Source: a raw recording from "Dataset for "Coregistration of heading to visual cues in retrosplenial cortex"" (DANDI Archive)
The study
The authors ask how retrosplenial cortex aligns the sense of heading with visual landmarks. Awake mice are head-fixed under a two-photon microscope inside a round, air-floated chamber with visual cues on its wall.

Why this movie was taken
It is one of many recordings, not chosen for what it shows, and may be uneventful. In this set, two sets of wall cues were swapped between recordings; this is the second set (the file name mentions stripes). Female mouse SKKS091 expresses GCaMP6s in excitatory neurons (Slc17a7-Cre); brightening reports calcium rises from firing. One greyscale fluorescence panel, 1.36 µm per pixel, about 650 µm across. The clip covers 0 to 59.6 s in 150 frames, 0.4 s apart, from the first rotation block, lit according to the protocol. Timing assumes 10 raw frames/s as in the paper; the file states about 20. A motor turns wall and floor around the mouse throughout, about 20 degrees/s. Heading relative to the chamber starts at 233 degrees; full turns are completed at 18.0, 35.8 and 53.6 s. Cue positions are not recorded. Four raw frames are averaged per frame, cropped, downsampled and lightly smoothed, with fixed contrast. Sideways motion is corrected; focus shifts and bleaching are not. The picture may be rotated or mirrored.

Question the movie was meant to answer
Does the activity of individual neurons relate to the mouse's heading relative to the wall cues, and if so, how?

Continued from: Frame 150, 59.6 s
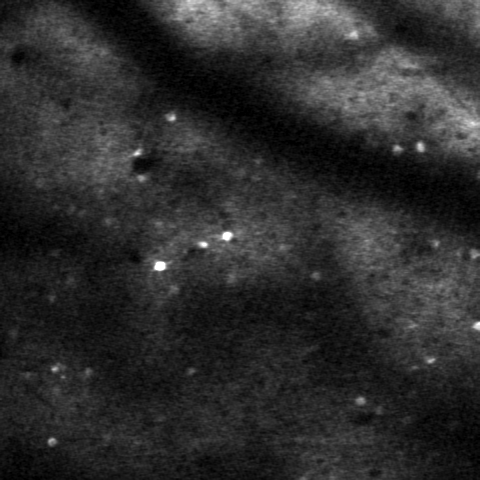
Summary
Retrosplenial excitatory neurons receive visual landmark, head-direction and self-motion input; here GCaMP6s reports their firing as calcium rises. During just over three turns, activity was sparse and kept changing hands: small groups of somata brightened and decayed over seconds, while most cells stayed in the haze of neuropil. A right-hand group fired at about 4–10 s. The central neuron was intense early, faded by 13.6 s, recovered by 15.6 s, was mostly dim from about 32 to 36.4 s, then fired until about 54 s and again from 58.4 s. The cell below and left of it was bright at 0 s, lost by about 4 s, active again at about 21–23 s, intense at about 28–44 s, dipped, and was bright from 48 s. Opposite changes in adjacent cells support real firing. The background texture shows no clear sudden focal shift apart from moments masked by mesh interference, but it drifts slowly, so very faint cells remain uncertain.

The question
Partly: one neuron behaves as a heading- or cue-tuned cell should, while the most conspicuous cells do not. A neuron near the right edge switched on at 6.0, 24.0 and 41.6 s, each time within about 10 degrees of the same heading (about 350–356 degrees, a little earlier if GCaMP6s lag is allowed for). It brightened within about a second and declined over several, and its neighbour kept a different time course. Weaker activity at about 12–17 s on the first turn and unequal peaks show that it is not perfectly reliable. Across the field, 8 of 177 bright spots repeated their time course on all three turns, against about 3 expected by chance, a modest excess; several of these were strong on one turn only.

The central neuron argues against fixed tuning: it was intense at 0 and 18.0 s but dim at 35.8 s, at the same heading, and silent at 56.0–57.6 s at headings where it had been intense three times. Its close neighbour rose roughly 11–13 s into each turn but also near 22 s, only 4 s into the second. In another recording of the same field, with the other cue set and the logged heading fixed at 36–37 degrees, the central neuron was bright for nearly a minute and then faded, and its close neighbour stayed bright, so neither needs rotation to fire or, for the central neuron, to fall quiet. Rotation speed was nearly constant, so a speed signal alone could not give the right-edge cell a preferred heading; but without cue positions or darkness, a landmark entering view, a floor cue and internal heading cannot be separated.

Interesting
1. The right-edge neuron kept its onset heading while its amplitude roughly halved after the first turn. This could be a landmark response that adapts, or heading tuning with variable gain. Confidence is moderate for the repeat (three passes, picked from many cells) and low for its cause; rotating or removing single cues, and turning the chamber in darkness, would test it.

2. The central neuron recovered at about 15.6, 36.8 and 58.4 s, roughly 21 s apart rather than 18 s. This fits slow state or arousal fluctuations better than heading. Confidence is low, with three events; longer recordings at several speeds, tracking pupil and running, would tell.

3. Some neurons stayed bright far longer than one GCaMP6s decay, which has a half-time of about 0.4–1.8 s in other mouse cortex recordings [PMC4177405]; the cell below and left did so for about 15 s. About a fifth of cells had an episode over 10 s both here and in the fixed-heading recording, so rotation is not required. Sustained or repeated firing is likely, though display saturation hides its course and slow calcium clearance is possible; cell-attached recording with imaging would distinguish them.

